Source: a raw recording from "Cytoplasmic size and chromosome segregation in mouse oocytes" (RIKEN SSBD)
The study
The authors artificially decrease (halve) or enlarge (double) the cytoplasm of mouse oocytes, film controls alongside, and follow the acentrosomal spindle and the chromosomes through meiosis I.

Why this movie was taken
It is one recording of many, made to compare oocytes of different cytoplasmic size. Whether this one is halved, doubled or a control was not recorded, nor was the meiotic stage at the first frame. Left panel: confocal fluorescence, maximum projection of 11 planes 4 µm apart. No markers are named; green (EGFP) is probably spindle microtubules and magenta (mCherry) probably chromosomes, both inferred. Right panel: transmitted light, middle plane only. 200 frames, about 5.04 min apart, 0 to 1003 min; 0.119 µm per pixel, field 53 µm, so the whole cell may not be in view. Whole-field jumps are probably the microscope re-centring. Images are smoothed, gamma 0.8, with fixed contrast per channel, so a weak channel can show mostly background; bleaching is uncorrected. 26 frames are missing and black.

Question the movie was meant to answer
Does the amount of cytoplasm affect the spindle and the behaviour of the chromosomes in meiosis I, and if so how?

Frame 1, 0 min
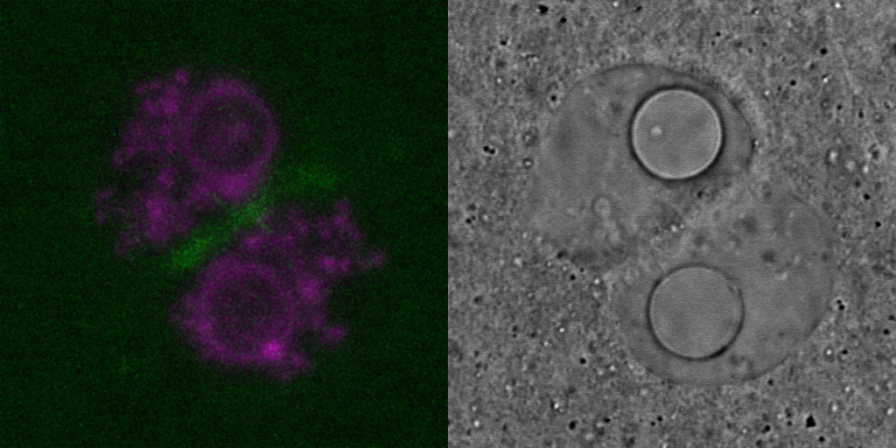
Two oocyte nuclei, the germinal vesicles, lie side by side in what looks like one continuous granular cytoplasm, with no membrane visible between them in this plane. This suggests that two nucleated oocytes were fused, giving extra cytoplasm but also a second chromosome set. The cell edge is outside the field; because cytoplasm fills even the corners, the cell must be at least about 75 µm across. Mouse oocytes are usually 70-80 µm (PMC4728387), so this argues against a small, halved cell but cannot show doubling.

Each nucleus is still in prophase I arrest or just leaving it: smooth nucleoplasm excludes the cytoplasmic granules, and a large, round nucleolus persists. The probable chromatin marker rims each nucleolus and extends outward in clumps, as in the surrounded-nucleolus state known from grown, transcriptionally quiet oocytes. The probable microtubule marker is concentrated in the cleft between the nuclei, perhaps around organizing centres gathered there; no spindle exists yet.

In mouse oocytes generally, rising CDK1 activity breaks down the envelope and condenses the paired chromosomes (bivalents). Lacking centrosomes with centrioles, the oocyte builds its spindle from many organizing centres and chromatin-driven microtubule assembly, then moves it to the cortex to divide asymmetrically. The experiment asks whether cytoplasmic volume, by supplying spindle material and diluting nuclear factors, alters spindle assembly and chromosome alignment. Here, two nuclei could complicate that test: they may build separate spindles or share one.

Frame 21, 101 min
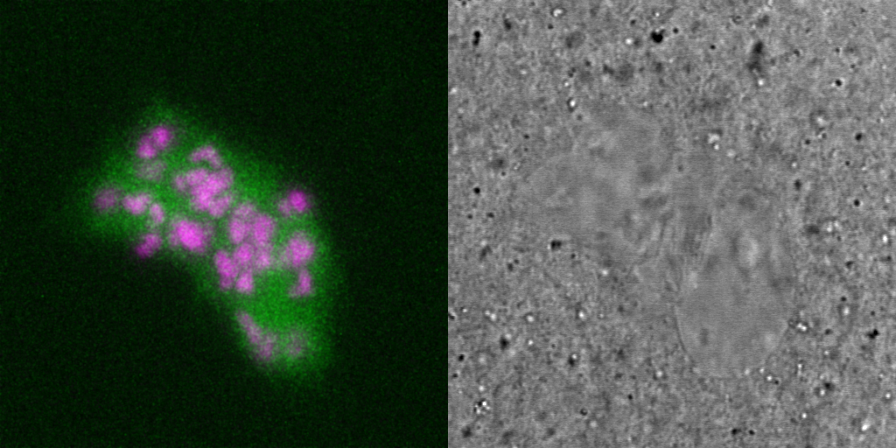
Both nuclei have left prophase arrest, and their chromosomes now lie in one shared microtubule mass. Both germinal vesicles are intact at 55 min; at 60 min their outlines look ragged and both nucleoli have shrunk by about a fifth, and by 71 min nuclei and nucleoli are gone, leaving two clumps of strongly condensed chromatin. Such close timing fits a common rise in CDK1 activity, which is known to drive envelope disassembly, nucleolar dissolution and condensation. By 101 min the clumps have loosened into compact bodies, probably bivalents, too overlapped to count.

The microtubule signal between the nuclei fades to a minimum at about 45-55 min, returns from 60 min as the envelopes fail, then rises strongly around the chromosomes. This probably reflects tubulin entering the former nuclear space and chromatin-driven (RanGTP) assembly, with organizing centres contributing. The mass is continuous across both chromosome groups and excludes granules, strengthening the case for shared cytoplasm and favouring a joint spindle over two separate ones. It has no clear poles yet, and the chromosomes are scattered rather than aligned.

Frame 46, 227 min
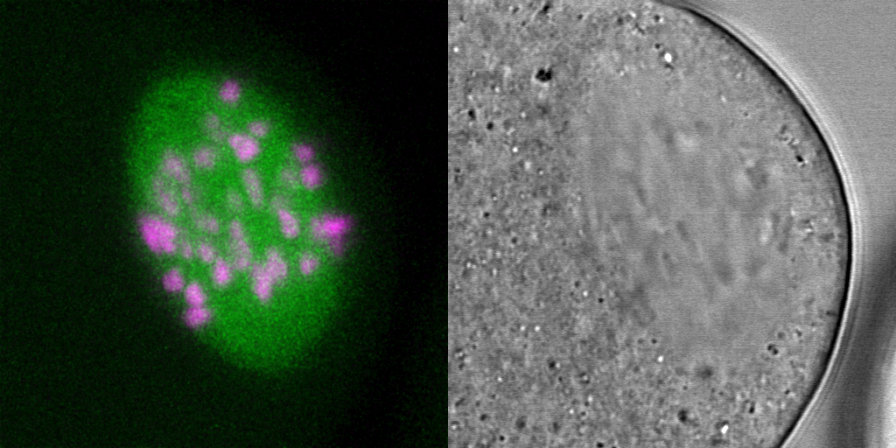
The two chromosome sets now share a single elongated spindle with broad, pole-like ends, so the joint outcome has won over two separate spindles. The bent, two-lobed microtubule mass filled in by 161 min, stretched to about 43 µm at 181 min and became an ovoid about 38 by 24 µm by 227 min, probably through microtubule sorting and organizing-centre clustering by motors such as kinesin-5.

The bivalents first separated and spread, many onto the mass's surface. By 207 min they were leaving the ends and crowding into a broad central zone. Several now stretch along the long axis, suggesting pulling at their kinetochores, but some remain well off centre: this is prometaphase, without a tight plate.

The spindle has also become peripheral. Its gap to the nearest cortex falls from about 16 µm at 146 min to 6 µm at 176 min, and its centre comes about 10 µm closer, before both hold steady; it then lies roughly parallel to the cortex. Actin-driven spindle migration probably contributes, as known in mouse oocytes, although elongation, cell rotation or deformation could too.

The visible arc has a local radius near 35 µm, slightly less than the minimum implied when cytoplasm filled the whole field. The cortex is therefore locally more curved here and cannot size the cell; extra cytoplasm and two fused nucleated half-cells both remain possible.

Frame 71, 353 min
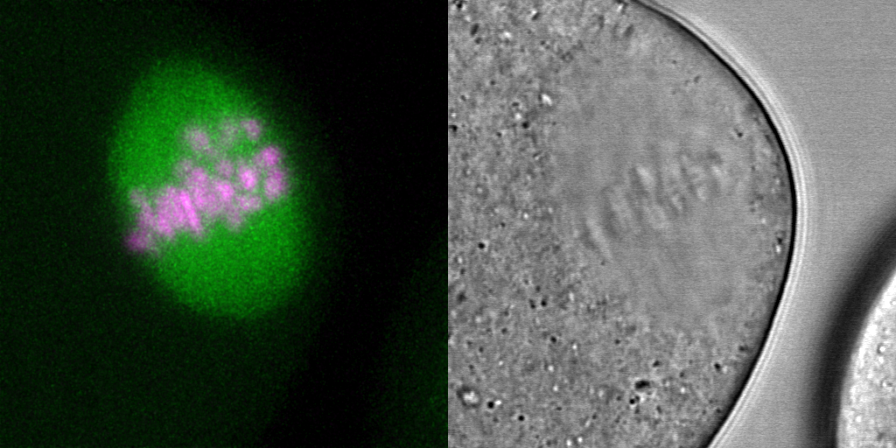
The oocyte is congressing its bivalents into one equatorial band that spans both chromosome sets, although alignment is incomplete. Until about 262 min the bivalents stay spread over most of the spindle, many stretched along its long axis; by 282 min most have gathered centrally. Spindle length barely changes over those 20 minutes, so this is real congression, not tilting. The band then tightens more slowly, to about 12 µm deep by 333-343 min, and is about 20 µm across at 353 min. This probably reflects maturing kinetochore attachments pulling toward both poles, with chromokinesins pushing arms inward. One end is compact, while at the cortex-facing end several bivalents lie toward the same pole. They may be late aligners, but a tilted plate would look similar, and bivalents there were tighter at 333 min.

The spindle shortens gradually from about 38 to 31-32 µm and keeps broad ends; real contraction or tilting could explain this. It remains side-on to the nearby cortex, and chromosomes have not separated, so this is late prometaphase.

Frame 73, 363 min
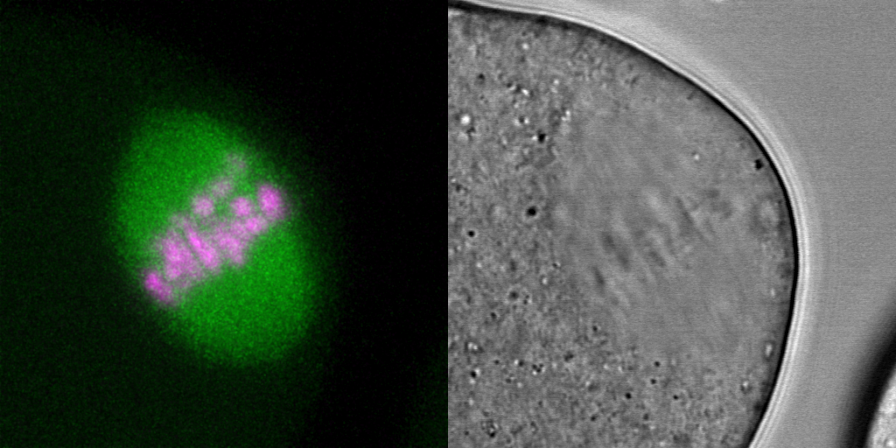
The oocyte is still aligning its chromosomes and shows no sign of anaphase. The main row of bivalents remains continuous across the spindle, and those farthest off it now lie about 6 µm away instead of roughly 8 µm. These stragglers all sit toward one pole and do not form a matching second set, so homologs have not begun separating. The small approach could be late congression, but the outliers now form a row parallel to the main one, so a plate seen obliquely fits at least as well.

Many bivalents appear as rods along the spindle axis, and transmitted light shows faint streaks in the same direction, probably microtubule bundles pulling kinetochores toward opposite poles. Spindle length holds near 32 µm, so the earlier shortening did not continue here. The plate's angle shifts as the nearby cortex changes outline, suggesting that the cell is rotating or deforming rather than the chromosomes moving within the spindle.

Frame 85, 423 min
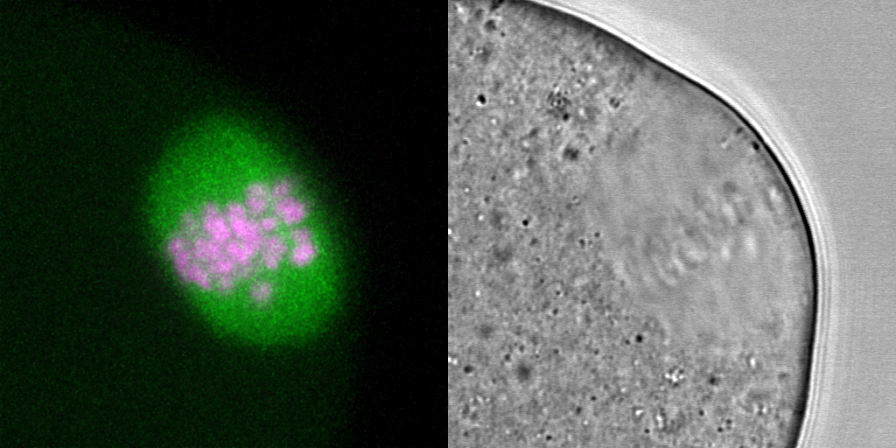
The oocyte remains in prometaphase or metaphase I, and its spindle has probably tilted for a while, turning the chromosome plate partly toward us. Between 363 and 383 min the band opens into a field of bivalents reaching toward both poles; it stays broad to 413 min, then narrows within about 10 min. The spindle's projected length slips only from about 32 to 30 µm as the band opens, which a modest tip of a 20 µm disc would produce, so many chromosomes need not have detached and realigned together. Transmitted light, which samples one plane, often still shows a compact row, especially at 413 and 423 min.

Tilting does not explain everything. The spindle measures 27-28 µm from about 403 min and recovers hardly at all as the band narrows by 423 min, so some of its shortening is probably real.

This strengthens the oblique-plate reading of the earlier "stragglers", although a few outlying bivalents could be truly misaligned. The open view resolves roughly twenty or more bodies, with others overlapping, consistent with two chromosome sets. They form no two matching groups, so homologs remain joined, probably by cohesin awaiting APC/C-driven cleavage.

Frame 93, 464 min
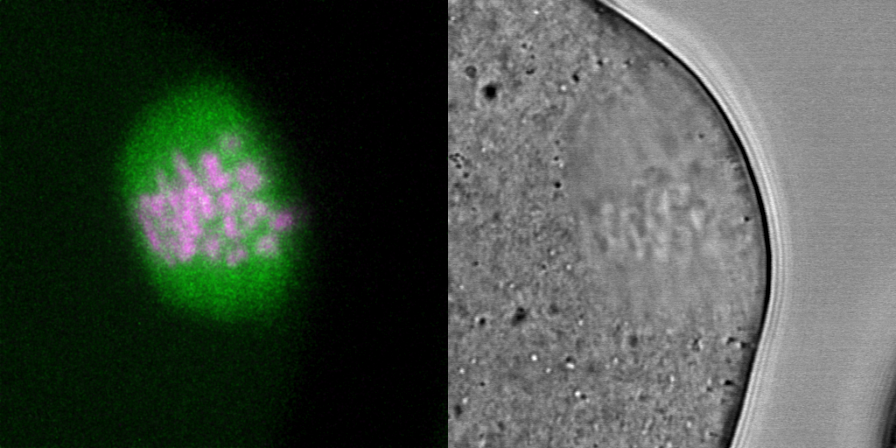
The oocyte is still holding its homologs together after more than six hours of spindle assembly, and its chromosome array has loosened again rather than settling into a tight plate. The bivalents sit in a fairly compact band at 428-438 min, open from 444 min into a rounded field of mostly compact bodies at 459 min, then appear more rod-like along the spindle axis at 464 min.

This time the spindle's projected length is nearly unchanged, about 28 µm at both 428 and 459 min, and transmitted light shows chromosomes spread about 9 µm along the axis in a single plane. Tilting alone therefore explains the opening less well than I argued. Some bivalents are probably truly off the equator, oscillating or correcting unstable attachments.

The rods suggest tension from both poles, but no gap separates two sets, so anaphase is not evident. One bivalent lies at the spindle's cortical margin from 438 min. The spindle remains side-on, within about 3-4 µm of the cortex.

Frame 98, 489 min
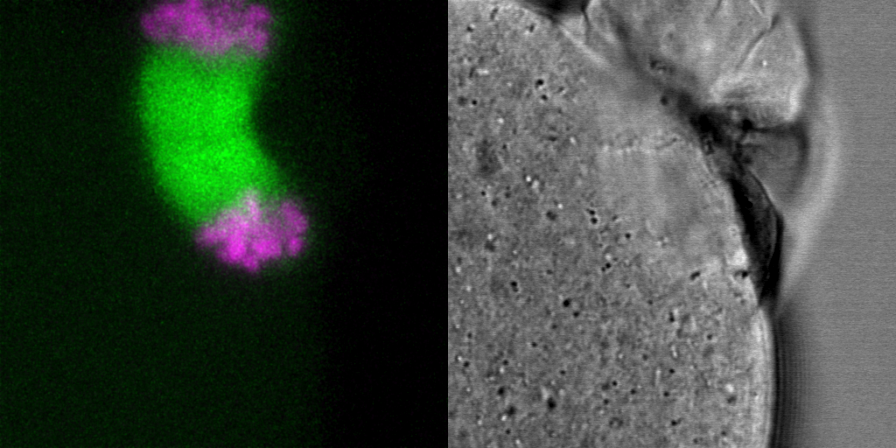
The oocyte has gone through anaphase I: its homologs have separated into two dense chromosome sets with centres about 25 µm apart, presumably after APC/C activated separase to cleave cohesin on the chromosome arms. At 474 min the chromosomes still form one broad field without a gap, so the split and most of the travel took at most 15 min, roughly 6.7-7.2 h after nuclear breakdown.

Microtubules now fill the space between the sets and have largely gone from beyond them, and the array has narrowed to about 13 µm and brightened. This suggests bundling and sliding of antiparallel midzone fibres. A granular line across the array in transmitted light probably marks their overlap. No chromosome is left there, so despite the loose array before anaphase, I see no laggards, though the far set is partly cropped.

Polar-body extrusion has already begun. The nearby cortex has thrown out clear, granule-poor lobes and folded inward beside the midzone, on the array's concave side, probably a one-sided furrow triggered by this cortex-parallel spindle. In projection the far set already overlies one large lobe, while the near set stays beside granular cytoplasm.

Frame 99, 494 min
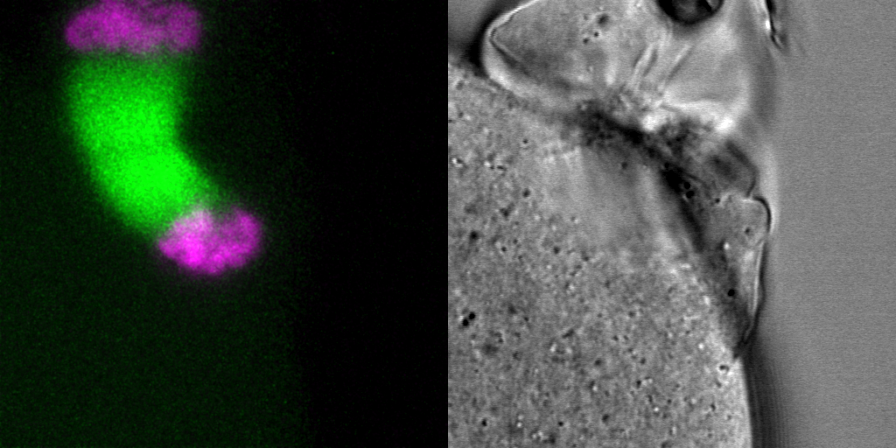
The oocyte is in late anaphase I, still elongating the array between its separated homologs, but far more slowly than in the initial split. The two set centres are now about 27 µm apart, up from 25 µm; cropping of the far set makes this gain approximate. Each set has packed into a smoother mass with fewer distinct bodies, and no chromosome trails between them.

The probable microtubule marker brightens in the middle and nearer half of the array, whose near end tapers, while staying dimmer beside the far set. This fits antiparallel bundling in the midzone, probably by PRC1 and kinesins, as known from other cells, although tilt could add to the unevenness.

The nearby cortex changes shape markedly. Clear, granule-poor lobes bulge outward, and the dark fold beneath them lies against the array's concave side, supporting one-sided furrowing. Actomyosin contraction probably drives both. The far set lies within the larger lobe in projection, and the array crosses the fold at its base, so the polar body is still forming there. The second bulge, beside the near set, holds no obvious chromosomes and may be a passing bleb.

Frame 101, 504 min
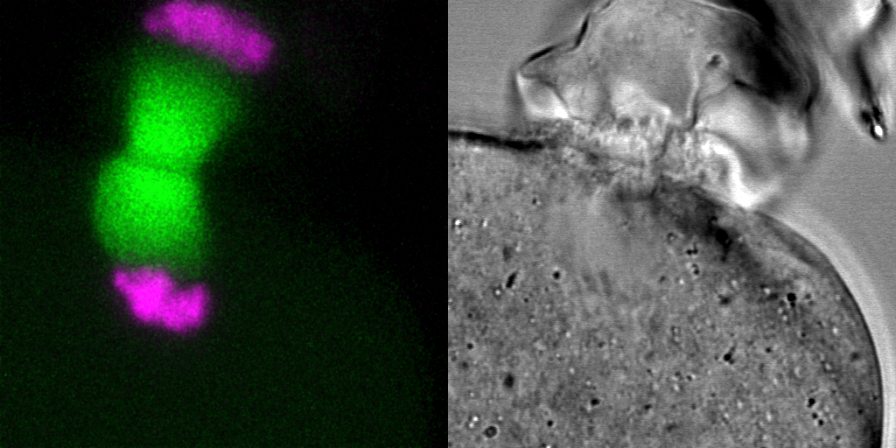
The oocyte is extruding a polar body: one homolog set lies inside the clear, granule-poor lobe and the other remains in the granular cytoplasm.

The microtubule array stays broad at 499 min, then pinches to about 8-9 µm by 504 min at the neck where the lobe meets the oocyte, probably squeezed by a contractile actomyosin ring. A dark line across the waist sharpens; it probably marks tightly packed midzone overlap that excludes the marker. Cytokinesis is incomplete, since microtubules still span the neck.

The array straightens and now points outward from the cortex, so spindle rotation probably accompanied extrusion. The set centres are about 32 µm apart, partly through straightening. The side bulge beside the retained set swells at 499 min, then merges into a smooth, rounded cortex, like a bleb being reabsorbed. The polar-body lobe, over 30 µm wide, looks large, perhaps reflecting the long shared spindle.

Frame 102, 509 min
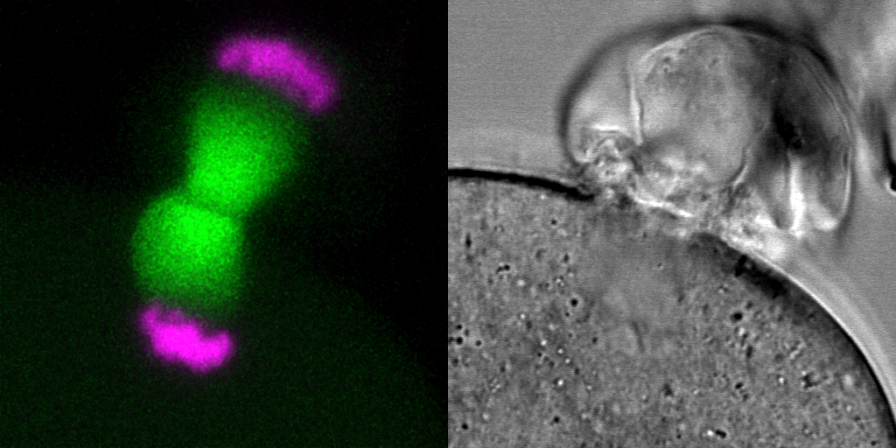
The oocyte holds its division waist almost steady while the anaphase array lengthens a little more. The waist where the polar body joins stays at about 8 µm, so any tightening of the probable actomyosin ring in these five minutes is too small to detect. The dark overlap line stays at the waist and microtubules still cross it, so abscission has not occurred. The retained half-array is rounded, while the outer half flares toward its chromosomes, an hourglass shape that fits squeezing at the neck.

The homolog sets move from about 32 to 34 µm apart, though slight cropping of the outer set at 504 min may exaggerate this gain; elongation is clearly slowing. The outer set spreads as a smooth, curved plate and the inner one stays compact, with no chromatin between them. The array now points almost straight out from the cortex.

The ragged polar body has rounded into a smoother but folded lobe, about 34 µm wide, as cortical tension probably evens out. The oocyte arc here suggests a radius nearer 45-55 µm, favouring enlarged cytoplasm over my half-cell alternative, although flattening near the neck could inflate it.

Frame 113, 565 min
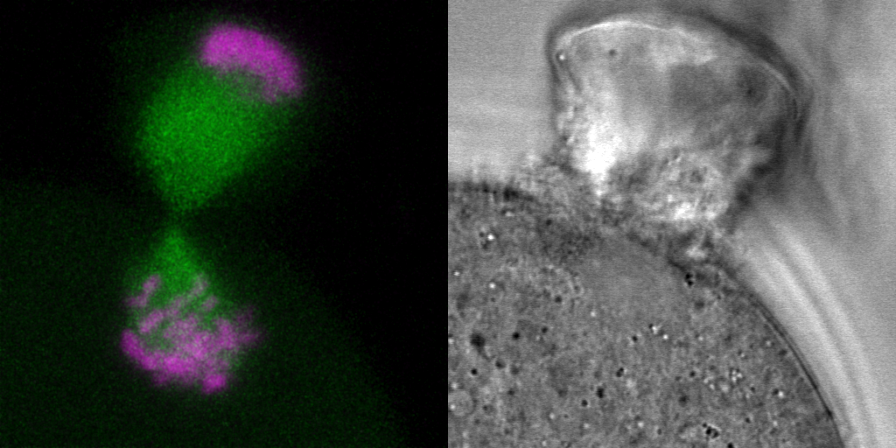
The oocyte is finishing polar body I cytokinesis and moving straight toward meiosis II. Its retained chromosomes keep their compact crescent until about 529 min, then loosen, and by 565 min they are distinct rods spread about 14 µm along the microtubule cone, toward the neck. No nucleus reforms around them, which fits CDK1 reactivating, as known in mouse oocytes, so that these probable dyads begin interacting with a new spindle. Chromokinesins or kinetochore motors could be drawing them into the remaining half-array.

The waist now tightens steadily, from about 8 µm to about 5 µm by 549 min and 3 µm or less by 565 min. The microtubule signal dims sharply between 554 and 565 min, leaving a dark gap at the neck. Abscission is possible, but a tightly packed midbody that excludes the marker would look similar.

The polar body's chromosomes stay a smooth plate while its microtubules turn diffuse, probably disassembling. Its surface repeatedly folds and bulges, so cortical tension has not settled as I suggested at 509 min. The centres of the two sets stay about 32-34 µm apart, so anaphase elongation is over.

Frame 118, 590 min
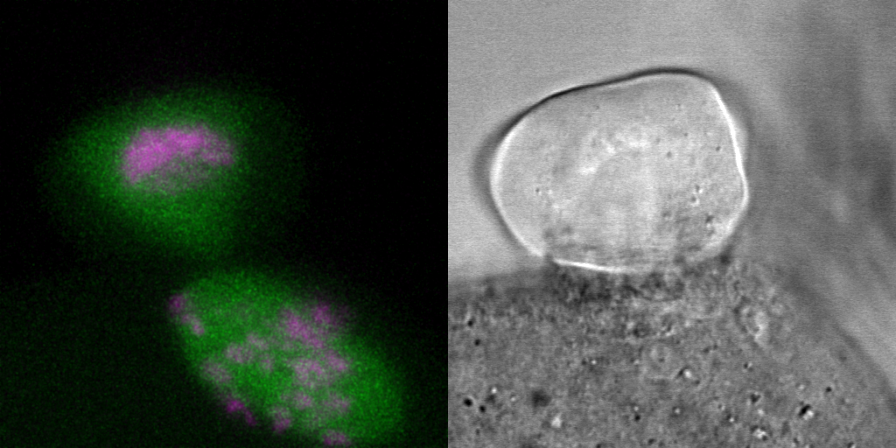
The oocyte has rebuilt its retained half-array into a bipolar spindle for meiosis II, going straight into a second M phase without reforming a nucleus. The microtubule cone loses its link to the neck by 575 min, then lengthens across the old anaphase axis from about 23 to 33 µm by 590 min, although tilting into view may add to this. Motor-driven sorting of microtubules newly assembled around chromatin probably creates the second pole. This long spindle fits a large cytoplasm, but two chromosome sets could also contribute.

The probable dyads spread over the spindle and its surface, some near its ends, without a plate: this is prometaphase II. The spindle lies roughly parallel to the cortex beside the polar body.

The polar body builds no matching spindle; its microtubules stay diffuse and its chromosome plate becomes looser and uneven. Its outline smooths and a sharp boundary appears at its base, making abscission likelier, although a thin midbody could persist outside this plane.

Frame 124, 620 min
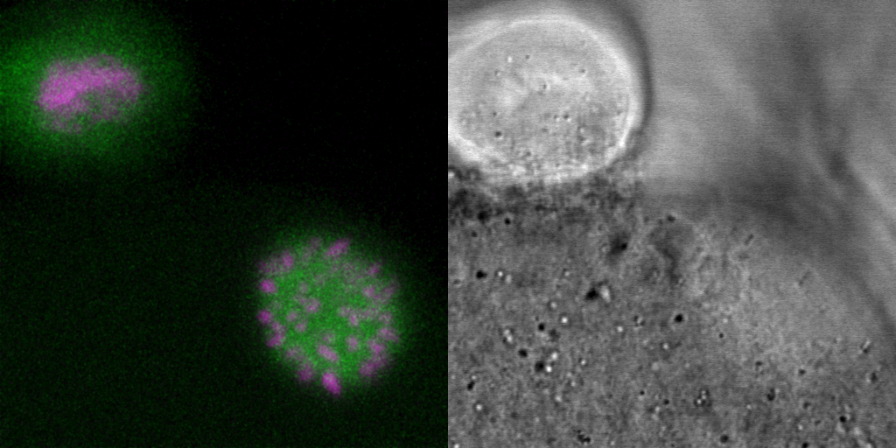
The oocyte's meiosis II spindle has gathered its chromosomes toward the equator and then probably swung round so that we look down its axis. By 600 min both spindle ends have cleared and the probable dyads form a loose central band, so congression took only about 10-15 min. That is not much quicker than the main gathering step in meiosis I, about 20 min, but it follows bipolarity far sooner, within about 25 min of the first bipolar outline. In mouse oocytes generally, meiosis II spindles become bipolar much faster than meiosis I spindles (PMC7253481). From 605 min the projected spindle rounds up, reaching about 17-20 µm across at 620 min, close to its earlier width. That fits an end-on view better than collapse. Dyads are spread across this disc and around its rim, as a broad plate seen face-on would look; depth along the axis can't be judged.

This view separates roughly thirty or more bodies, supporting two chromosome sets sharing the spindle. Its centre lies about 39 µm from the polar-body chromosomes, up from 28 µm; it may be moving along the cortex, or the oocyte may be rolling.

The polar body folds once more, then rounds. Its chromosomes stay clumped, and it builds no spindle.

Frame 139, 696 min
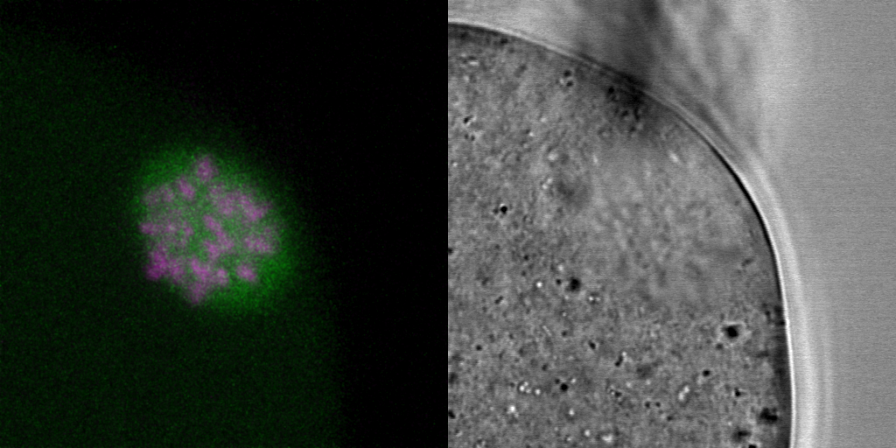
The oocyte is holding a meiosis II spindle beside its cortex, with no sign of sister-chromatid separation. Its probable dyads remain a disc about 16-18 µm across for 76 minutes, supporting a broad plate seen face-on. This fits metaphase II arrest, which in mouse oocytes depends on Emi2 restraining APC/C, though an end-on view could hide small misalignments.

Microtubules increasingly extend past the dyads on the cortical side from about 655 min. The spindle is probably leaning so one pole comes into view, although uneven microtubule growth is possible; its axis may still be largely parallel to the cortex.

The spindle moves from about 39 to 47 µm from the polar-body chromosomes by 645 min, then stays near that distance until they leave the field. Rolling of the oocyte or sliding along actin-rich cortex could explain this. The polar body still builds no spindle.

The sharply focused cortex now suggests a radius of 40-45 µm, weakening my 45-55 µm estimate and leaving enlargement uncertain.

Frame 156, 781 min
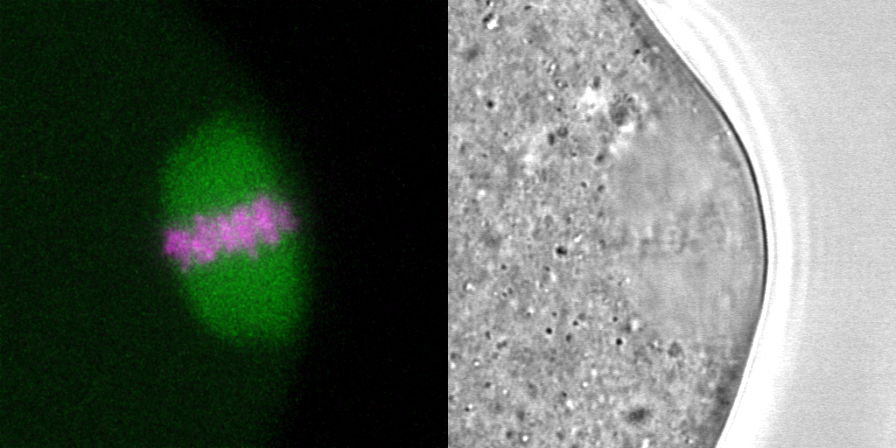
The oocyte is holding a bipolar metaphase II spindle with one tight equatorial plate. As the spindle swings into side view, mostly by 736 min, the field of probable dyads becomes a band about 16 µm across. That matches the earlier face-on disc, which strongly supports the end-on reading. The band thins to roughly 5-6 µm by 766 min, through the last of the tilt, better alignment, or both. No dyads lie off it and no gap divides it, so the arrest interpretation holds. Both chromosome sets appear to share this plate.

The spindle is about 29 µm long with broad ends. It lies parallel to the cortex and within 1-2 µm of it. The cortex bulges over the spindle while its flanks flatten. In mouse oocytes generally, chromatin-derived RanGTP induces an actin cap with a surrounding myosin ring, so a similar remodelling is probable here, although cell rotation may simply reveal it in profile. This local bulge makes my 40-45 µm cortical radius unreliable for cell size.

